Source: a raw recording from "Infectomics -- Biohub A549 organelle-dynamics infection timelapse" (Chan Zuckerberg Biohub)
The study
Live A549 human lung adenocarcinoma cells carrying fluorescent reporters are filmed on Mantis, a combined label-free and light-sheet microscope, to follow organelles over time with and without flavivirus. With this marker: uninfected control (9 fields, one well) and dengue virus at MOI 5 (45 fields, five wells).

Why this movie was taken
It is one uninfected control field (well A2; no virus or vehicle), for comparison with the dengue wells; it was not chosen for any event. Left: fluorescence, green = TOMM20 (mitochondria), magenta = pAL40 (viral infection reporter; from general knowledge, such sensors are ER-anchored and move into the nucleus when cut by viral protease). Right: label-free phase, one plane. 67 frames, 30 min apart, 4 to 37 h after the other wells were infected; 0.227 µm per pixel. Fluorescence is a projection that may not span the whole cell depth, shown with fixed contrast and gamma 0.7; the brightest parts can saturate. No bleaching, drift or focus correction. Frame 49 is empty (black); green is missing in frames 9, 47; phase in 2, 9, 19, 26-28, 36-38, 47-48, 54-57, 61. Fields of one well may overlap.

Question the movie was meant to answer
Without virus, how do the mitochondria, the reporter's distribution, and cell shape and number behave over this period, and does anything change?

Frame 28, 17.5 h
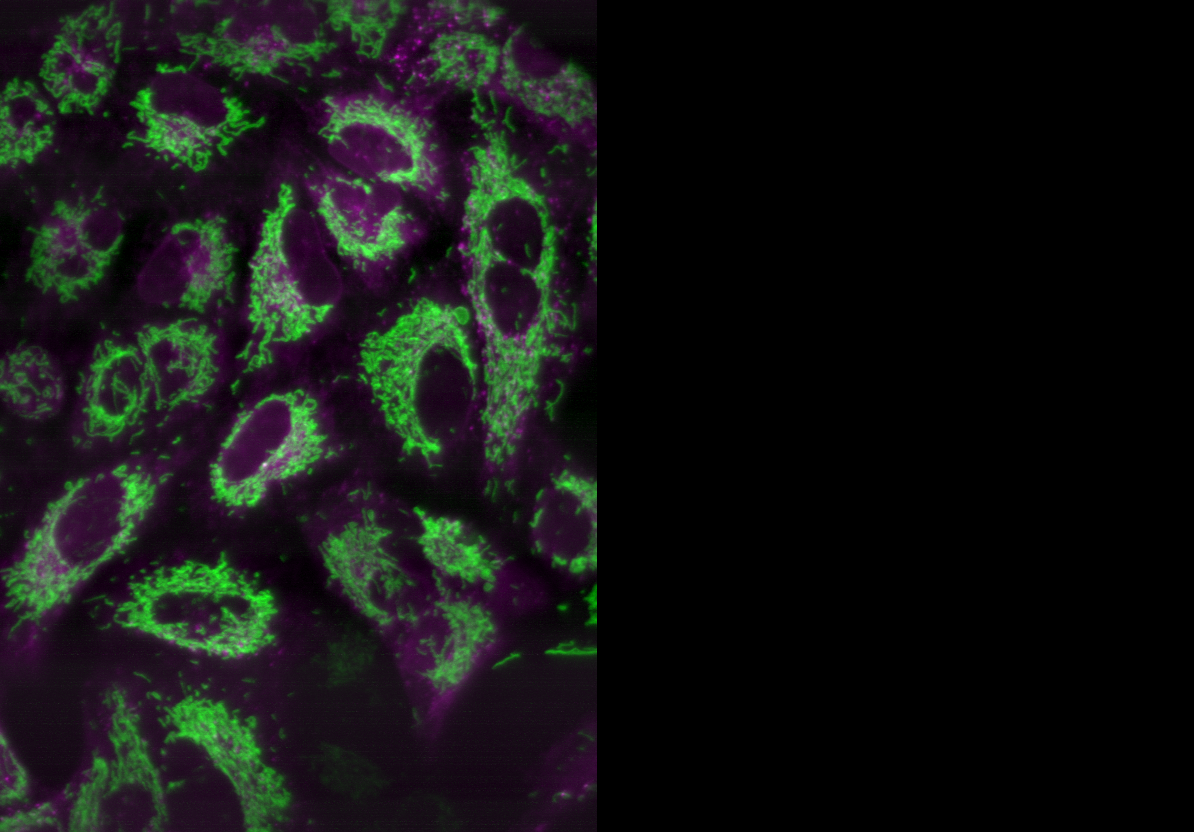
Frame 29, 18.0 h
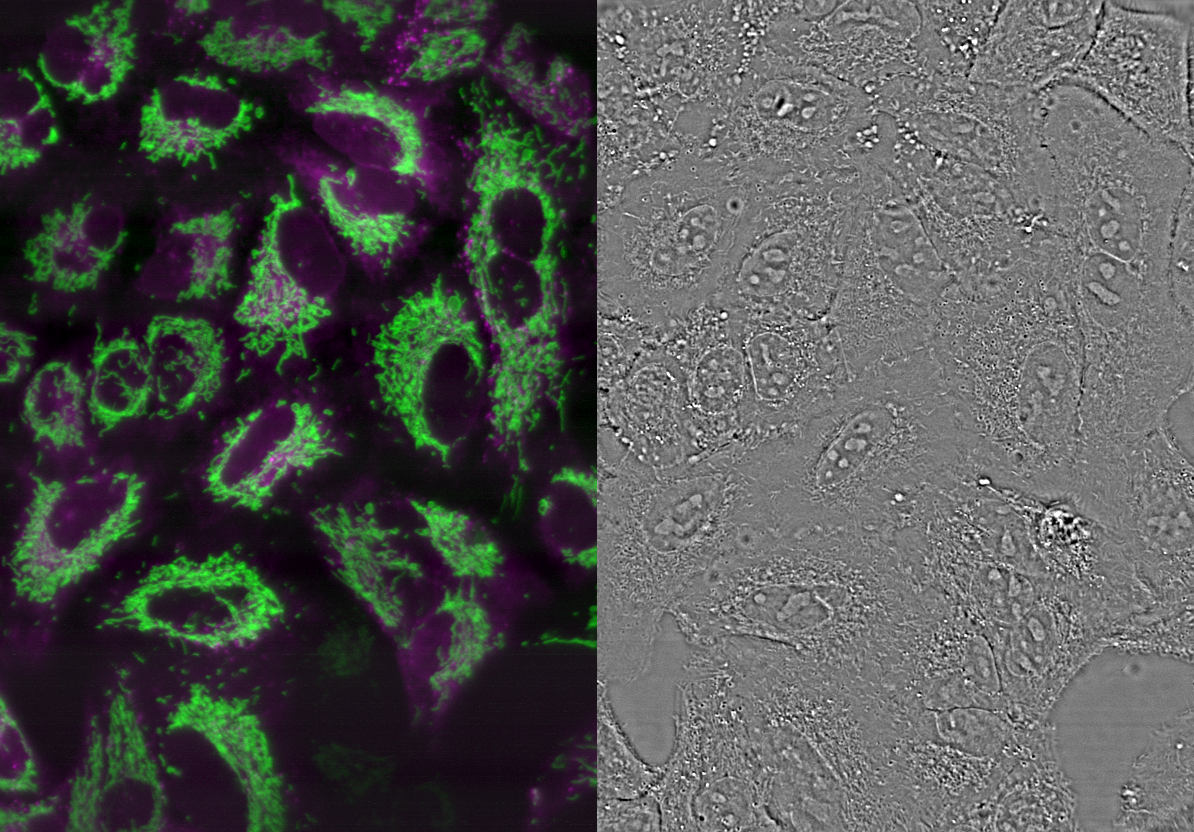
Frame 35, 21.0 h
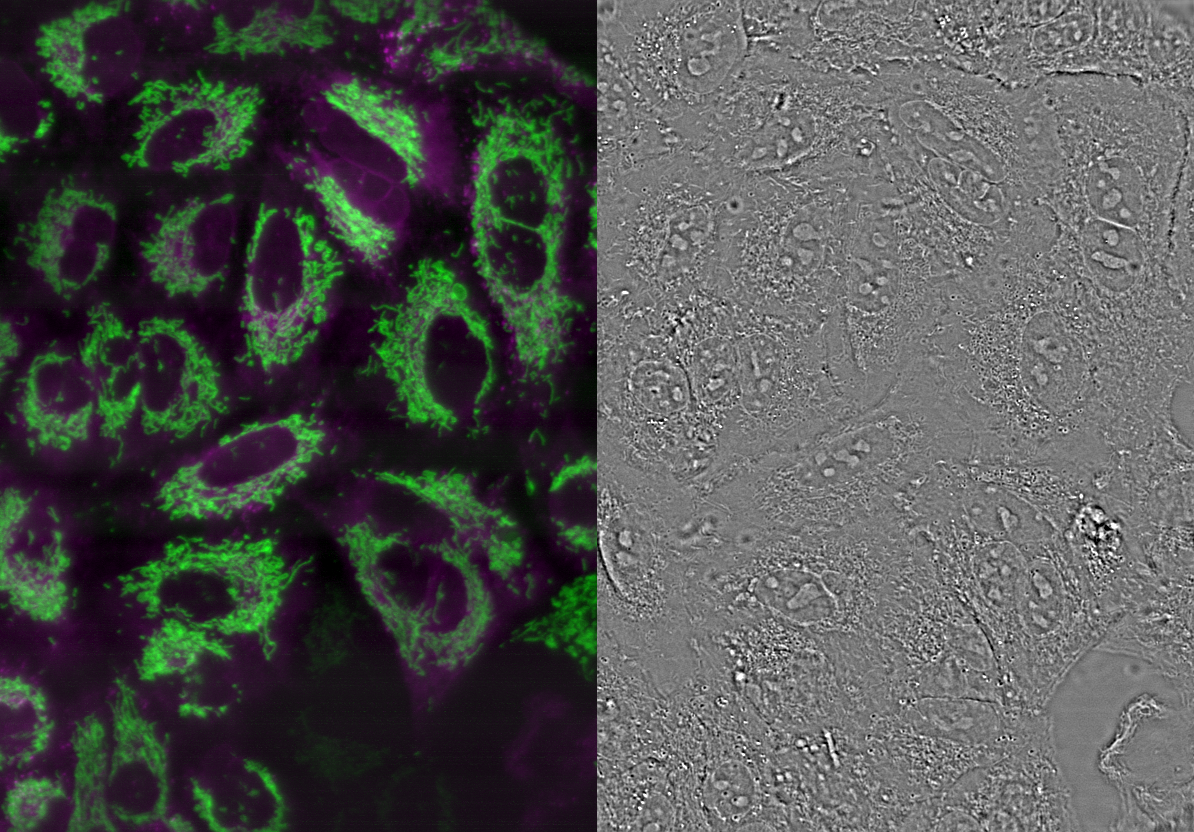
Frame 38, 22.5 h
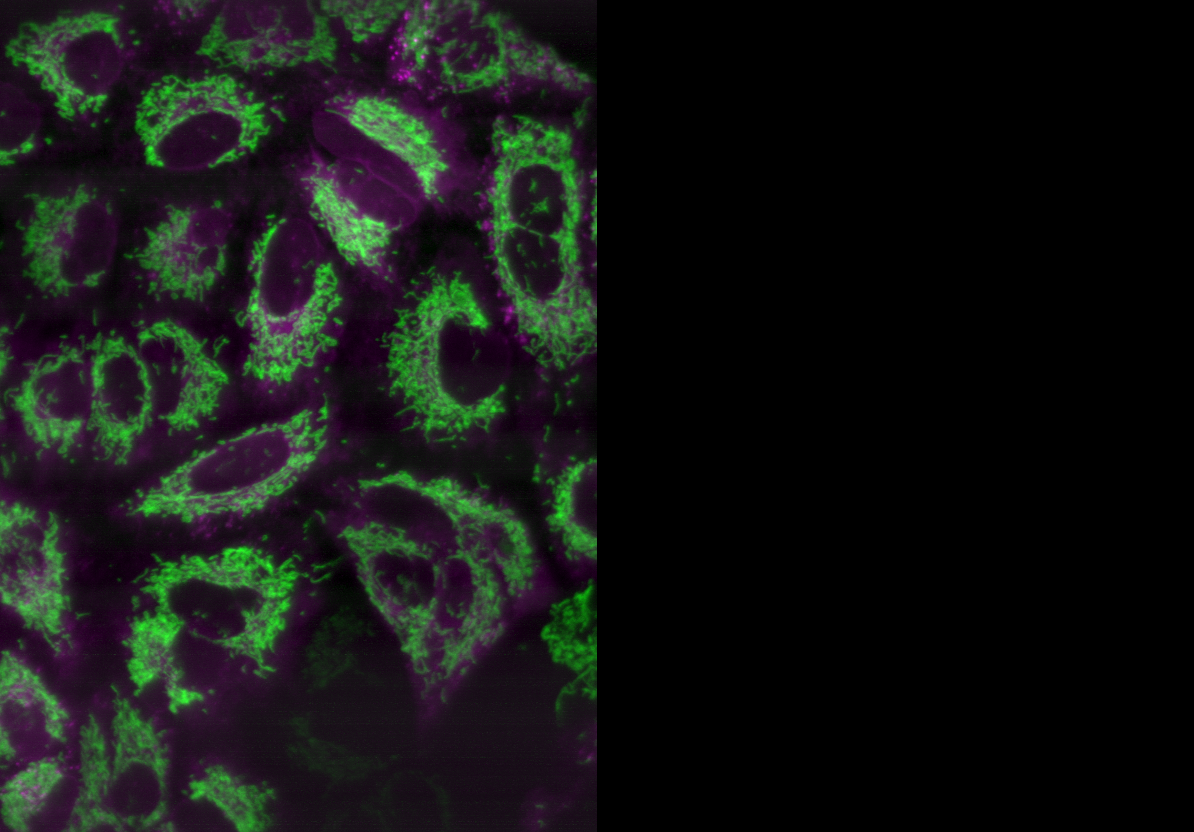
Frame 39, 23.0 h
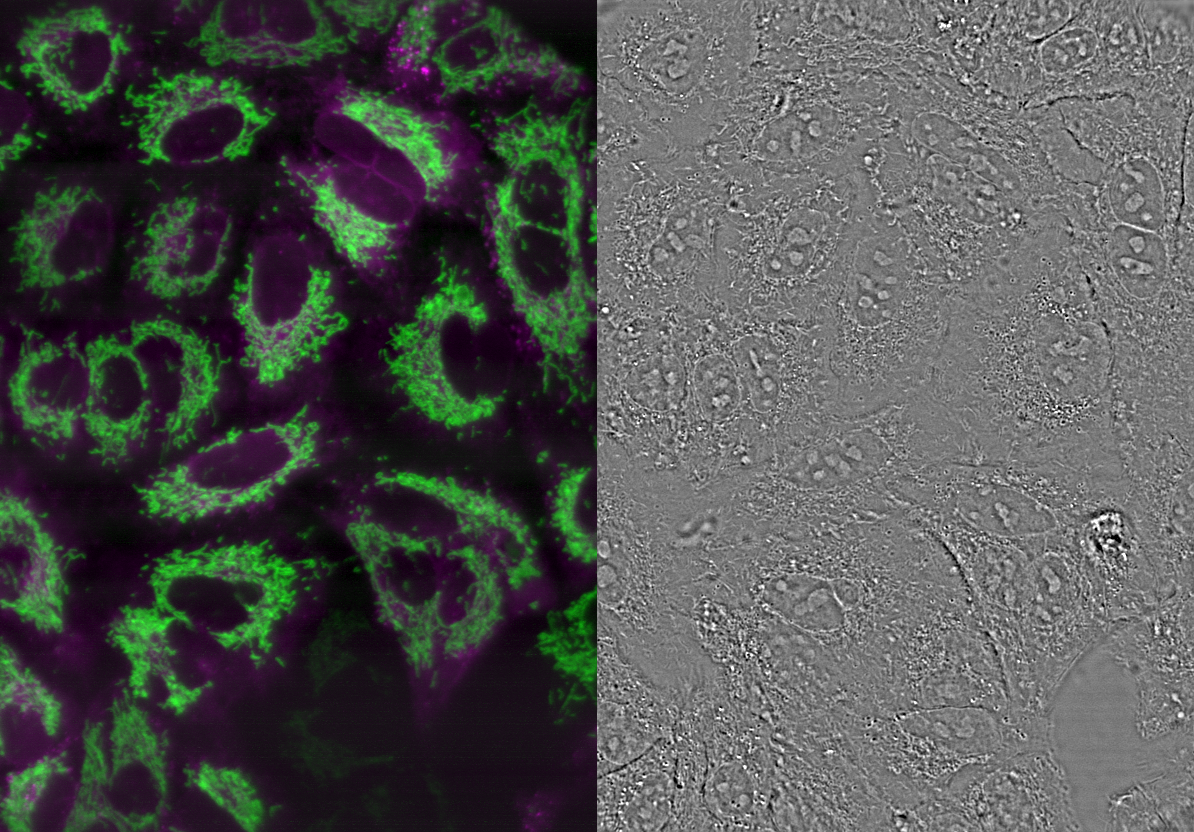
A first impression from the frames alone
Nuclei in a high-reporter lineage stay partitioned by envelope-like lines for about 20 h. Frames: after division by 17.0 h, branching pAL40 lines cross the closely apposed nuclei from about 19 h. They outline several lobes, sometimes one small rounded lobe, and shift in pattern through 37 h. One nucleus looks smooth at times, such as 32 h. Most neighbours show at most a single plain rim. Inference: chromosome missegregation with micronuclei or multilobed reassembly is one explanation. The notes do not raise another: abundant ER-anchored reporter may itself expand or fold the envelope, since this is the high-reporter lineage. Overlap of two nuclei in projection is a third.

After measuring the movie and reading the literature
Sister nuclei keep shifting folds after division
In one pair of uninfected lung cancer sister cells, the nuclei carried deep, changing folds for about 18 hours after division, and 25 of 73 scoreable nuclei across four uninfected fields were also notched or lobed, with no detected link to reporter brightness.

Three decisive tests could not be run: z-slices, a DNA or lamin marker, and reporter-free cells. What follows establishes that the lines are there, not what causes them.

A bright cell near the top of this uninfected field rounds up at 16.5 h and has become two daughters by 17.0 h. Its nucleus beforehand was large and oval with a smooth outline in phase, although pAL40 showed a hazy band across it. From about 19 h the two daughter nuclei lie side by side, and in all 26 frames I viewed from then to 37 h at least one carries pAL40 lines that divide it into lobes.

The lines are real boundaries. In 4 of 4 windows chosen around a cleft they are 2.0-2.5 times as bright as nearby nucleoplasm, and single-plane phase, which does not depend on the reporter, is brighter along them, in register within two pixels. Some other frames show them poorly in phase. Projection may hide how deep the folds are, but is unlikely to have made them.

The lines move, appear and disappear within 0.5-1 h; many enter from the nuclear edge and end inside. One small round lobe at 28.5 h is no longer seen at 30.5 h. That fits folds better than stable micronuclei, but a chromosome error at the preceding division is not ruled out.

Lobing is not confined to this pair. In shuffled, contrast-normalised crops from four fields of the control well I scored 25 of 73 nuclei lobed or cleft, with 18 more unscoreable; fields ranged from 2 of 14 to 10 of 21. One dim multilobed control nucleus stayed lobed for 13.5 h. Lobing did not track reporter brightness (p = 0.97 by median, 0.38 by upper quartile). Against that reading, both daughters are in the brightest tenth or so, lobed nuclei were slightly brighter by upper quartile, and every cell carries the reporter. Scoring was by one observer on hand-picked nuclei.

In this pair 27 of 33 marked clefts opened away from the cell's mitochondria and 6 did not. These are repeated views of two nuclei without a null, so this is only a lead.

The record says nothing about nuclear shape and has no paper. Dynamic, reversible folds in live epithelial nuclei are published (PMC13650492), as are lobulated A549 nuclei under TGF-beta (PMC11647624). I infer ordinary nuclear folding. The use is a caution: lobed nuclei in dengue wells need this baseline before virus is blamed.

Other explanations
1. ER-anchored reporter folds the envelope: about 8% as main cause. The decisive test, reporter-free cells, cannot be run. For: the two daughters rank 0.90 and 0.95 in brightness of 73 nuclei; by upper-quartile intensity lobed nuclei are slightly brighter (median 0.118 against 0.110, p=0.38). Against a dose effect: median ring 0.084 lobed against 0.091 smooth (p=0.97); upper quartile without the lineage p=0.64; lobed in low/mid/high brightness thirds 7 of 28, 12 of 22, 6 of 23. A weak or threshold effect is not excluded: the ring includes neighbouring cells and the sample is small.
2. Chromosome missegregation, micronuclei or multilobed reassembly: about 8% as main cause. The test, a DNA marker, is missing. For: clear lines within about 2 h of division; large mother nucleus with a hazy band; a transient small rounded lobe. Against: partitions remodel and the small lobe is no longer seen 2 h later.
3. Overlap of two nuclei in projection: about 3%. Z-slices not available. Against: nuclei lie side by side and matching lines occur in single-plane phase.
4. Display, gamma or bleed-through artefact: less than 1%.
5. Dengue: no virus was added to this well, and pAL40 does not fill nuclei as it does in the dengue field.

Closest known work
Nearest: PMC13650492 (opened, passages only): inward nuclear-envelope folds in live untreated epithelial cells are dynamic and reversible at low density and longer lasting under crowding. Same phenomenon; differs in cell type (MCF10A, RPE1) and lamin B1 marker. What is left as new is only a description: one A549 sister pair followed for 18 h without treatment.
PMC11647624 (opened, passages only): crumpled and lobulated nuclei in MDA-MB-231, and in A549 with TGF-beta, dependent on vimentin. Same cell line; stained cells, TGF-beta, no time course in the passages read.
PMC13327547 (opened, passages only): progerin gives pronounced lobulation after division. Same timing; different protein and cells.
PMC9640912 (opened, passages only): ER-anchored dengue protease reporter in U2OS, the sensor class assumed for pAL40; passages read report no lobing.
PMC5527285 (abstract only): actomyosin drives cancer-cell nuclear dysmorphia.

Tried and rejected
Display or bleed-through artefact: rejected. Overlap of two nuclei: made unlikely, not tested with z-slices. Reporter dose: no association found; the same scoring classed both daughters as lobed, so it detects the visible case, but it had limited power. Failed cytokinesis: a dark gap separates the daughters in places, but no membrane marker, so not excluded. Cleft orientation: one pair, unblinded, no null; a lead only. Fifth movie opened but not viewed. Followed dengue-well cell: cleft at frames 28-44, nearly smooth at 48, notched at 56, smooth at 64; one cell, not a comparison of infection with control.

